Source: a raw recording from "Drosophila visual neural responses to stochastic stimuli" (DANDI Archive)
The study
The authors image neurons of the motion-detection circuit in the optic lobe of living fruit flies viewing visual stimuli. They alter ion channel expression in single cell types to ask how input timing sets the speed tuning of motion detection. T4 (light edges) and T5 (dark edges) are direction-selective; T4 receives excitation from Mi1 and Tm3 and inhibition from Mi4 and CT1.

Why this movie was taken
It is one of many recordings, from flies with different cell types manipulated and from genetic controls. In this female, tetanus toxin blocks synaptic output of Mi4 (T4T5_GC6f_Mi4_TNT). T4 and T5 express GCaMP6f, brighter when calcium rises; two-photon excitation at 930 nm. Left: fluorescence, fixed contrast. Right: dF/F against each pixel's 25th percentile in this clip, black -47.7% to white +576.5%, so no change is dark grey. The clip is the first 59.69 s (780 of 12762 raw frames), 4 averaged per frame, about 0.31 s apart assuming 13 Hz (the series header says 3 Hz, taken as an error). Smoothed by 1 px; frames appear already motion-corrected, so black margins or jumps can be artefacts, and stripes or uniform flicker are probably stray stimulus light. Scale, orientation and the stimulus shown are not recorded.

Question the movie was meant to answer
How does T4/T5 calcium behave over time, and where, during a visual-stimulus session with Mi4 output blocked?

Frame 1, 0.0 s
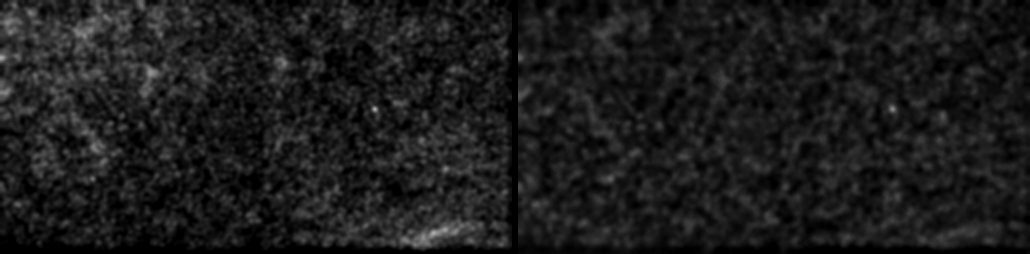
T4 and T5 are the fly's first direction-selective neurons, and GCaMP6f reports their calcium here. In earlier work, T4 dendrites were placed in the medulla and T5 dendrites in the lobula, and both send axons to four lobula plate layers, each tuned to one motion direction. T4 compares light signals from neighbouring points in space: fast excitation from Mi1 and Tm3 meets GABAergic inhibition from Mi4 and CT1, offset in space, so timing decides which direction and speed drive the cell. In this fly, tetanus toxin cleaves synaptobrevin in Mi4 and stops its vesicle release. T4 therefore loses one inhibitory arm but should keep CT1, while T5, which Mi4 is not known to contact directly, should be less affected. Lost inhibition could broaden or prolong T4 responses.

At this moment the population is near its resting calcium level: dF/F is almost uniformly dark grey, with no layer or column standing out. Baseline fluorescence is weak but uneven, stronger in a diffuse patch and a thin band at the tissue margin, probably reflecting denser labelled processes. The single bright point in the close-up could be an active varicosity or photon noise; one frame cannot tell. T4 and T5 share the indicator, so layer identity remains unassigned.

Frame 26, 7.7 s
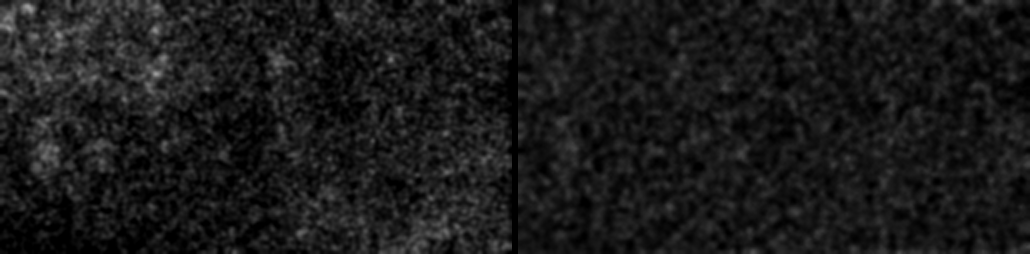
A restricted group of T4/T5 processes goes through a calcium transient and returns close to rest, while most of the labelled tissue stays quiet. Next to the diffuse brighter patch, a cluster rises faintly at 2.5 s, is strongest around 3.7 s, weakens through 5.2 and 6.5 s, and is near baseline by 7.7 s. The 3.7 s frame is shifted, but the rise outlasts the shift, so movement alone is an unlikely cause.

Calcium probably enters through voltage-gated channels as excitation depolarizes neighbouring columns that view the same part of the scene. GCaMP6f usually decays within about a second, so a several-second fall suggests continuing or repeated drive. Missing Mi4 inhibition could prolong it, but so could a long stimulus, and T5 may contribute; this needs a control fly.

The isolated bright point at 0.0 s was probably noise, since similar points appear briefly elsewhere.

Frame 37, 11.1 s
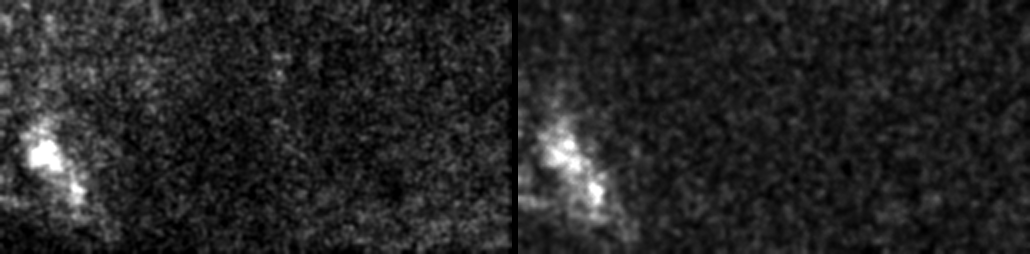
A small group of neighbouring T4/T5 processes is now strongly activated. The cluster below the diffuse patch is near rest at 10.5 s but by 11.1 s forms an elongated strip of bright spots, some near the top of the dF/F scale. Its raw signal rises too, where weakly fluorescent processes already lay, so a low baseline does not create the event. The rest of the field shows only a slow, uniform rise in background since about 9 s. That is probably stray light from a brightening stimulus, and it is too weak and too even to explain the strip.

The spots are probably varicosities or dendrites of adjacent columns, depolarized together as a feature crosses their receptive fields, with calcium entering faster than it is cleared. A brightening scene suggests a light edge, which would favour T4 over T5. Loss of Mi4 inhibition could enlarge such a response, but this fly alone cannot show it.

Earlier, two faint parallel bands near the opposite margin brighten from about 9.2 to 10.2 s and are gone by 10.8 s. The tissue hardly moves sideways meanwhile, so weak activity in other processes is more likely than movement, though a focus change remains possible.

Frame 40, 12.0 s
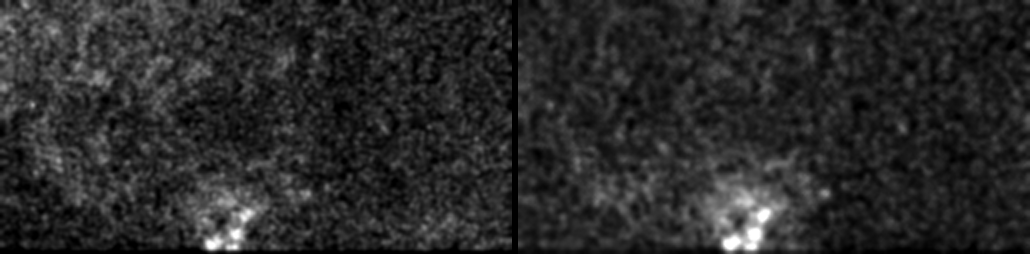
T4/T5 calcium activity is passing from one group of processes to the next, as expected when a moving feature crosses a retinotopic map. The strip active at 11.1 s spreads at 11.4 s into neighbouring processes farther from the diffuse patch, while processes inside the patch also rise weakly until 11.7 s. By then the first group has dimmed and a new group beyond it rises. By 12.0 s the first is close to rest and the activity is concentrated in bright spots at the edge of the imaged field, where any further spread would be missed.

Each group probably depolarizes as an edge or bar enters its receptive fields, and its calcium is cleared once the edge has left. A small tissue shift cannot explain this, because the quiet background does not travel with the signal.

The first group loses about two thirds of its signal within 0.6 s, so blocking Mi4 does not make every response last, and the slower decay around 3.7 s more likely reflected continued drive. The stimulus is not recorded, but the uniform background keeps brightening as the wave travels, which fits a light edge sweeping the display. T4 cells, which prefer light edges (PMC5582866), are therefore the likelier carriers.

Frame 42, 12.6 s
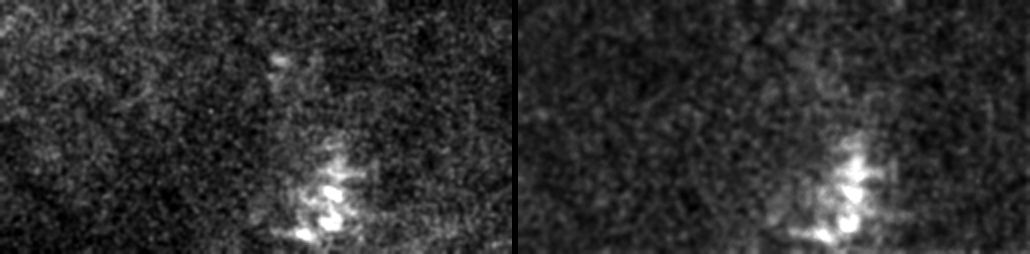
The calcium wave keeps crossing the T4/T5 map in the same direction, recruiting new processes as the earlier ones recover. At 12.3 s the group active at 12.0 s has lost about half its signal, while a broader, mottled cluster lights up farther from the diffuse patch. By 12.6 s the older part of that cluster has faded and a row of very bright varicosities or dendrites, probably from adjacent columns, dominates its far side. The wave did not leave the imaged field, as the last note allowed it might.

The narrow front with rapid recovery behind it fits an edge or bar exciting successive columns. If this is a light edge carried by T4, as the brightening background suggests, loss of Mi4 output has abolished neither the T4 response nor its fast decay, and remaining CT1 inhibition may help. A T5 contribution is not excluded. One travel direction cannot test direction selectivity. Sideways streaks at 12.6 s suggest tissue movement, so the spots' exact shapes are unreliable.

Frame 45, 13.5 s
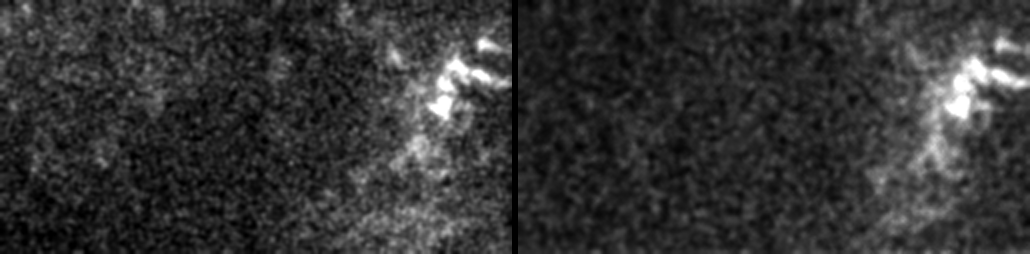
The calcium wave has moved on across the T4/T5 map, but its strength is uneven along the way. The bright row from 12.6 s fades to a weaker, mottled cluster by 12.9 s, as processes just beyond it rise. By 13.2 s activity is spread through faint, broad bands still farther from the diffuse patch. By 13.5 s a new, compact group at the far side, including elongated processes reaching the imaged edge, is very bright, with a dimmer trail behind it.

The trail is probably calcium still being cleared, or weak ongoing drive, in columns the feature has just crossed; the 12.6 s group itself is near rest within about 0.9 s, again arguing against a general failure to recover without Mi4. The diffuse phase may be fine dendrites or processes out of focus, and the bright spots thicker neurites or varicosities. Alternatively, drive varied, or tissue movement changed which processes were in the plane. The bright background still favours a light edge, and so T4, as the source of the wave.

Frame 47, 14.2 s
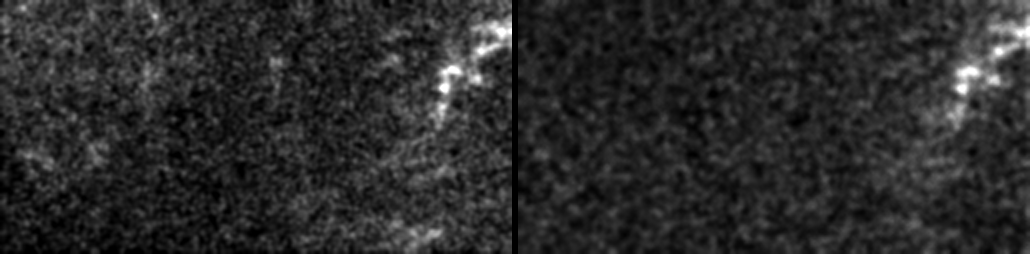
The calcium wave is reaching the end of the imaged T4/T5 map, and the processes behind it are recovering in the order they were recruited. At 13.8 s the compact group is still very bright, while its dimmer trail fades and diffuse activity appears beyond it at the field edge. By 14.2 s the trailing spot has nearly faded, the middle spots have shrunk, and processes at the edge remain strongly active.

This order fits a feature leaving successive receptive fields, with each column's excitation ending before its calcium is pumped out. The group stays bright longer than some earlier ones, for at least 0.3 s. Stronger or longer drive could explain that, as could weaker inhibition without Mi4. Its signal has about halved between 13.5 and 14.2 s, so recovery has begun, but how completely it will proceed is not yet shown. The top of the dF/F scale is saturated, so the exact peak is hidden. Changes in the shape of the elongated processes may partly reflect tissue movement.

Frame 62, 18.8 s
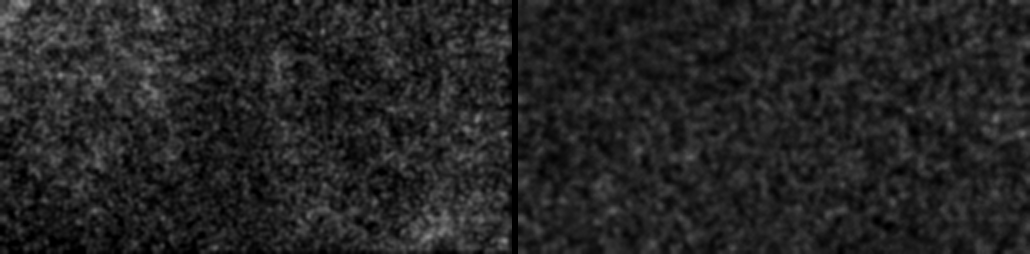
The T4/T5 population returns to rest in two phases, and no new wave follows. The group at the edge of the map loses about two thirds of its remaining signal between 14.2 and 14.8 s, consistent with drive ending and calcium being pumped out. A weak remainder in the same processes falls until about 16.0 s, rises again to a small second peak at 16.9 s, and is lost in noise by about 18.8 s. The rest of the map stays quiet, while the background light stays high, as if the feature had left a bright field behind it.

The fast fall matches earlier groups, but a tail of over 3 s is longer than GCaMP6f decay alone usually gives, and the second rise does not fit slow clearance by itself. Weak continuing or renewed drive, perhaps from the bright field, is more likely; reduced inhibition of T4 without Mi4 could add to it. Sideways movement is small, but a focus change could sharpen the processes at 16.9 s, so the tail's exact shape is unreliable.

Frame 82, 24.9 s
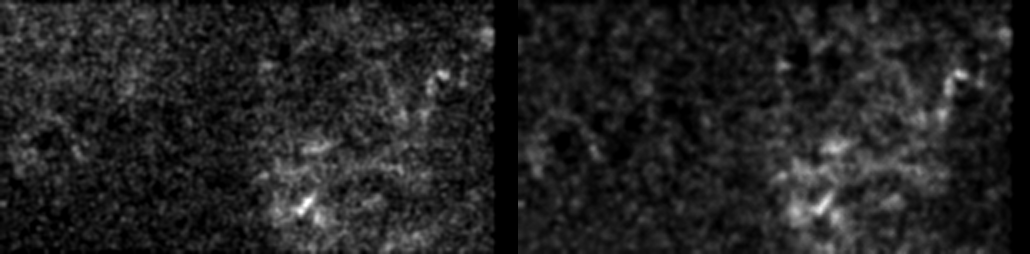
The T4/T5 map rests until about 21 s, then one site activates and a second wave crosses from beside the diffuse patch, along the same route as the first. At 21.5–21.8 s a compact structure at the far field edge becomes bright; it stays strong until about 23.4 s and is weaker by 24.3 s. It may be a varicosity or cell body with sustained calcium, or a structure that came into focus, since the tissue hardly moves sideways then.

At 23.1–23.4 s a few varicosities beside the patch light up strongly, and by 23.7 s they dim as others farther along rise. The front is faint at 24.0 s, then fills a cluster beyond the middle of the map by 24.6 s. By 24.9 s a short neurite, scattered varicosities and a fine mesh are active farther on.

The uniform background falls from about 21 s, as if the display were darkening. A dark edge moving the same way as the first, light edge would explain both, and T5, which prefers dark edges (PMC5582866), would probably carry this wave. The tissue shifts sharply at 24.6–24.9 s, so a focus change may add to the apparent spread.

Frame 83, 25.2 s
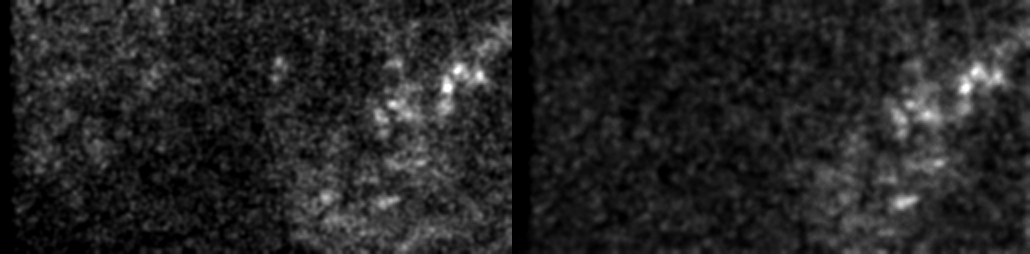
T4/T5 activity is shifting across the map: some processes active at 24.9 s are already losing calcium while others take over. The short neurite, the brightest structure at 24.9 s, has dimmed sharply along with the mesh around it. The curved chain of varicosities or neurites near the adjacent field edge is brighter and reaches farther toward that edge, and a cluster of bright spots has appeared beside it.

This sequence fits excitation leaving one set of columns as it builds in the next, continuing the second wave toward the far edge. The front looks broader than the first wave's. The neurite lost about four fifths of its signal within 0.3 s, much faster than other groups recover, and the tissue has shifted again, so it probably partly left the focal plane. The chain keeps its bent shape despite the shift, which makes its rise more convincing. The background is still darkening, so T5 probably contributes most, and the front's width need not reflect lost Mi4 inhibition of T4.

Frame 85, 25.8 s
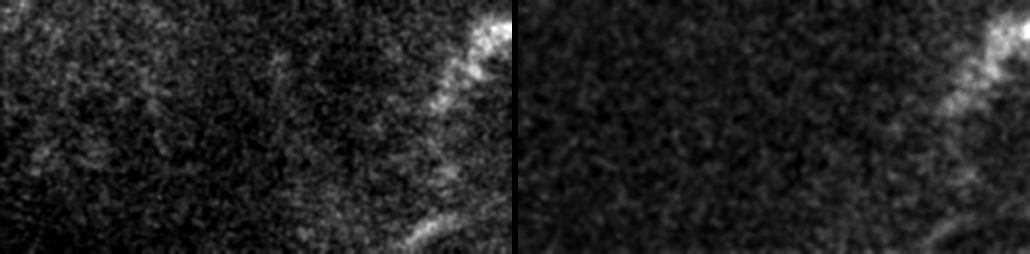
The front of T4/T5 calcium activity is narrowing and moving toward the edge of the imaged field, while the processes it has passed recover. By 25.5 s the short neurite and the mesh around it are near rest and the cluster beside the bent chain has dimmed, but the chain stays bright and new signal appears beyond it. By 25.8 s the chain's separate spots have given way to a broad, mottled band, strongest at the field edge.

This order supports a moving front, probably a dark edge driving successive columns of T5 as the background light falls. Recovery here is mostly complete within 0.6–0.9 s, as in the first wave, but in T5 that says little about losing Mi4 output, since Mi4 is not among the reported T5 inputs (PMC7069908). The change from spots to a diffuse band could mean that finer processes were recruited, but a change of focal plane is as likely, since the tissue is still shifting. The thin band at the tissue margin also brightens, mostly in raw signal, so it probably moved into focus.

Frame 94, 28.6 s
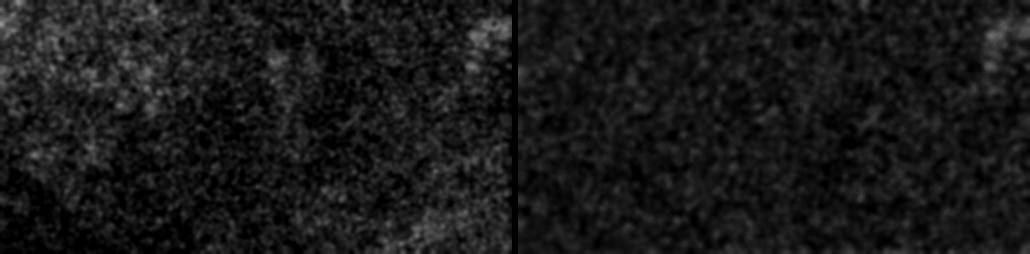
The T4/T5 processes reached by the second wave are recovering, and no new front follows. The broad band loses most of its calcium signal between 25.8 and 26.5 s. Its trailing end, nearer the columns already crossed, approaches rest by about 26.8 s, while the end at the field edge keeps a weak, fluctuating signal through 28.6 s. This order fits drive ending first in the columns the feature crossed first, with calcium then being pumped out.

The fast fall followed by a tail of nearly 3 s repeats the pattern after the first wave, in partly the same processes, so the slow phase is less likely to be a one-off. The background has now settled at its dark level. A tail after a probable dark edge as well as a light one argues against lost Mi4 inhibition of T4 as the main cause; weak continuing drive or slow calcium clearance at this site is more likely. The remainder alternates between a diffuse patch and a narrow strip, so a focus change could also account for part of it. The thin marginal band fades more gradually as its position shifts, consistent with it leaving focus.

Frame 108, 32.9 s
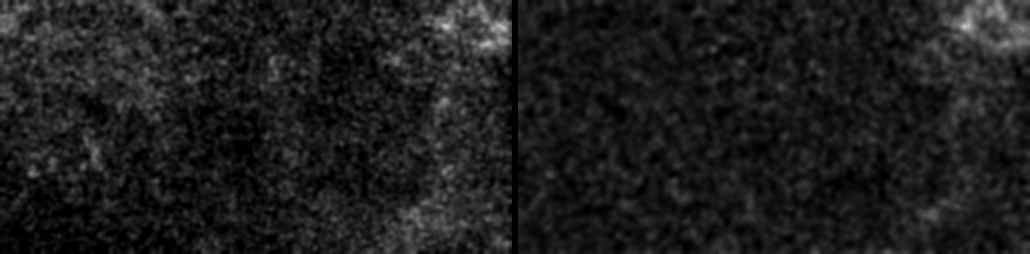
The T4/T5 map completes its recovery from the second wave, rests briefly, and then activates again at the far edge from the diffuse patch. The weak calcium tail there is still visible at 29.2 s, barely detectable at 30.2–30.8 s, and lost in noise by 31.4 s. It therefore probably lasted at least a second longer than the nearly 3 s in the last note. Slow clearance or weak drive remains possible, with or without a contribution from lost Mi4 inhibition.

Between 32.3 and 32.9 s, processes in the same region brighten abruptly, forming a curved strip with faint diffuse activity beside it and a weaker trace along the adjacent margin. Their fall to baseline first makes this a new activation, probably as a feature enters the receptive fields of those columns. The raw signal rises too, but faint structures also change elsewhere, so a focus shift could contribute. One frame cannot show whether this is another moving front, or whether T4 or T5 carries it.

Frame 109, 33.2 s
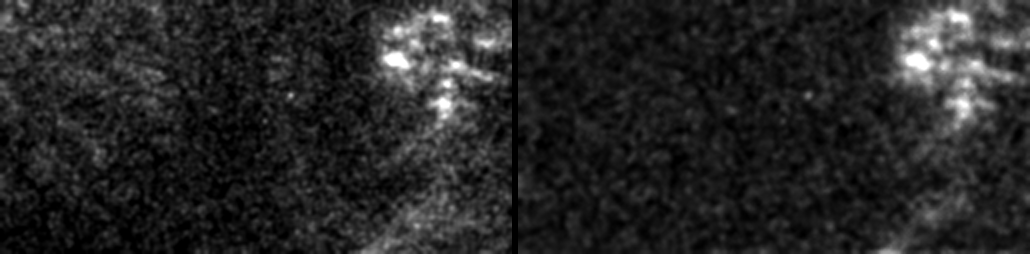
T4/T5 activity is now building strongly and spreading inward from the far edge of the map, toward the diffuse patch. The curved strip active at 32.9 s is still equally active at 33.2 s, while processes on its inner side, near rest a frame earlier, have become a large cluster of very bright varicosities and short neurites. The marginal trace stays in roughly the same place, so a bulk tissue shift is unlikely to have carried the strip there, though a focus change could alter which processes are seen.

This suggests a moving front travelling opposite to the first wave, though one step is thin evidence. The background light begins to rise again, so a light edge crossing the eye the other way, carried mainly by T4, is a reasonable guess. Much of the cluster lies in processes the outward waves left weakly active. That fits subtypes tuned to opposite directions, which send axons to separate lobula plate layers (PMC5582866), better than the same cells responding both ways.

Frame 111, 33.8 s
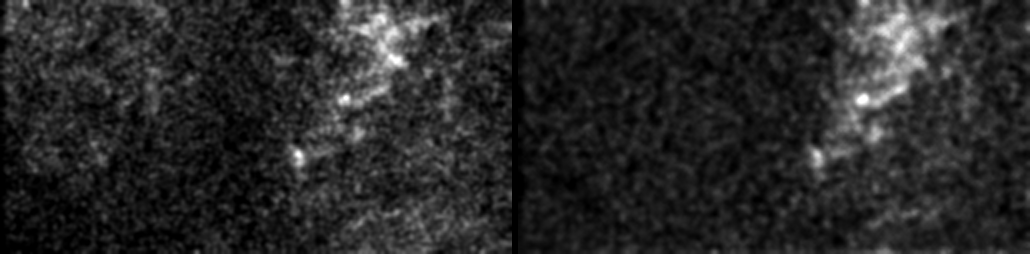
The third T4/T5 calcium wave is now clearly travelling inward, from the far edge toward the diffuse patch, opposite to the first wave. By 33.5 s the outer spots and neurites have dimmed while the inner side of the cluster fills into a bright arc. By 33.8 s the outer processes are near rest, the brightest varicosity has faded sharply in place, and activity lies in a slanted band of fine mesh, a short neurite and an isolated spot farther inward.

Three successive steps make the 33.2 s note's reversal much more convincing, and the background brightens with them, so this is probably a light edge crossing the eye the other way. If T4 carries it, fast decay behind the front again survives without Mi4 output. The front runs beside the strip of processes used by the first wave and overlaps it little. That favours neighbouring subtypes with opposite tuning over T4 cells that have lost selectivity, although focus may differ between waves. The tissue shifts at 33.8 s and the marginal trace changes shape, so some newly visible processes may have come into focus.

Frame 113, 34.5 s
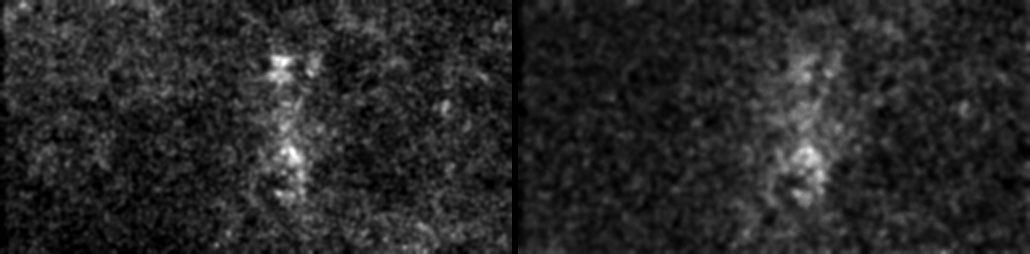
The third T4/T5 wave keeps moving inward toward the diffuse patch, with outer processes recovering as inner ones activate. By 34.2 s the slanted band has dimmed, fine mesh has filled in on its inner side, and the isolated spot has become one of the brightest structures without moving. That in-place rise supports real recruitment of this process, so focus change is a less likely cause there. A pair of spots further along the front also brightens, strongly in raw signal but modestly in dF/F, probably because those processes have higher resting fluorescence.

By 34.5 s the outer mesh is near rest, and the front is a narrow, weaker strip lying across the direction of travel, with faint diffuse signal ahead. This shape fits a row of columns viewing the same part of an edge or bar. The bright spot has lost about a third of its signal within 0.3 s, much like groups elsewhere, so ordinary calcium clearance can explain it. The background light is still rising, which keeps a light edge, and therefore T4, the likelier source.

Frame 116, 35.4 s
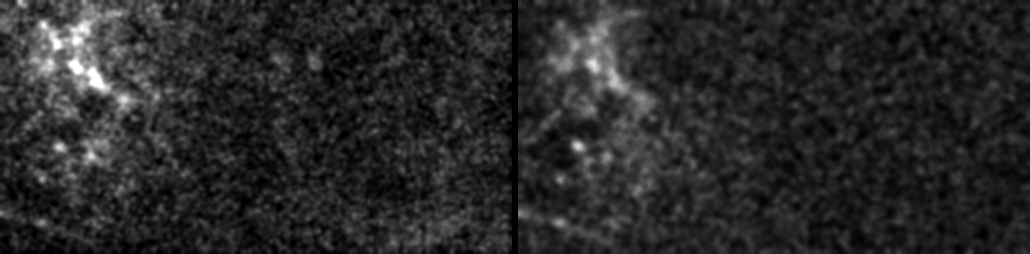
The third T4/T5 wave has now crossed the map and reached processes inside the diffuse patch, next to the area where the first wave began. The central strip dims by 34.8 s as scattered spots activate ahead of it. By 35.1 s a weaker mesh has taken over farther on, and by 35.4 s a branching chain of varicosities and neurites within the patch is very bright while the tissue behind is near rest. The strip that opened the first wave, just below, joins only weakly. The pair of spots from 34.5 s stays in place, visible in raw signal but at rest in dF/F, so sideways tissue movement did not carry the activity. It also supports higher resting fluorescence there.

The crossing takes about 2.5 s, similar to the first wave in reverse, which fits an edge or bar moving at a similar speed the other way. The surge at 35.4 s probably reflects strong drive in densely labelled processes. A thin marginal process brightens too, in the same place as at 11.1 s, so it is probably activated with its neighbours, though focus could contribute. The different endpoints again fit opposite-tuned subtypes, without lost selectivity.

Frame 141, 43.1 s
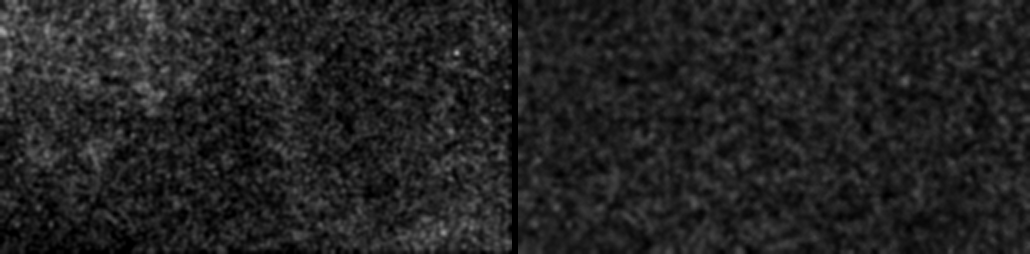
The third T4/T5 wave has ended, and the population is at rest, with no new front seen through 43.1 s. The branching chain that was so active at 35.4 s dims through 35.7 s and is near baseline by 36.3–36.6 s, and the thin marginal process has disappeared with it. The diffuse patch keeps its weak resting fluorescence, so the labelled tissue has not simply left view, although a focus change could have removed individual processes.

Drive probably stopped as the feature left these columns' receptive fields, and calcium was cleared within about 0.9 s. This wave leaves no visible tail: long tails followed both waves ending at the far edge, but not this one. Lingering drive or different processes there is therefore more likely than a general clearance defect or uniformly prolonged responses without Mi4. The background light stays high throughout, as after the first wave, yet the labelled processes stay quiet. A steady bright field therefore does not drive them detectably, and there is no sign of sustained spontaneous activity when Mi4 output is blocked.

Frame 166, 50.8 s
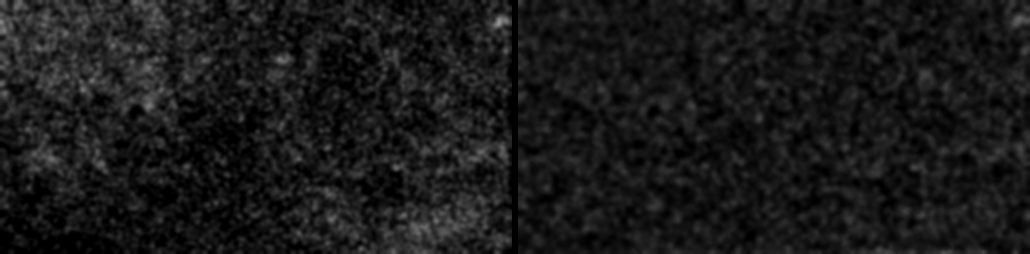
A fourth calcium wave crosses the T4/T5 map from the far side toward the diffuse patch, then the population returns to rest. The map is quiet until 44.9 s; at 45.2 s processes near the far edge activate, and by 45.5 s a mesh, varicosities and a branching neurite are active. A short neurite lights up mid-map at 46.5 s, scattered spots at 47.1 s, and processes in and around the patch by 47.4–47.7 s. By 48.0 s little remains except bright spots at the adjacent field edge, which fade over about a second and are gone by 49.5 s.

The direction and the crossing time of about 2.8 s resemble the third wave. The background light falls between about 46.5 and 50 s, so this is probably a dark edge repeating that motion, carried mainly by T5. It used some of the third wave's processes and few of the first wave's, as expected if T4 and T5 tuned to the same direction share a lobula plate layer. Apart from the brief edge spots no tail follows, supporting a direction- or site-dependent slow phase.

A compact spot at the far corner, where one lit up at 21.5 s, is weakly visible from 48.9 to 51.1 s; it may be a local process or a structure coming into focus.

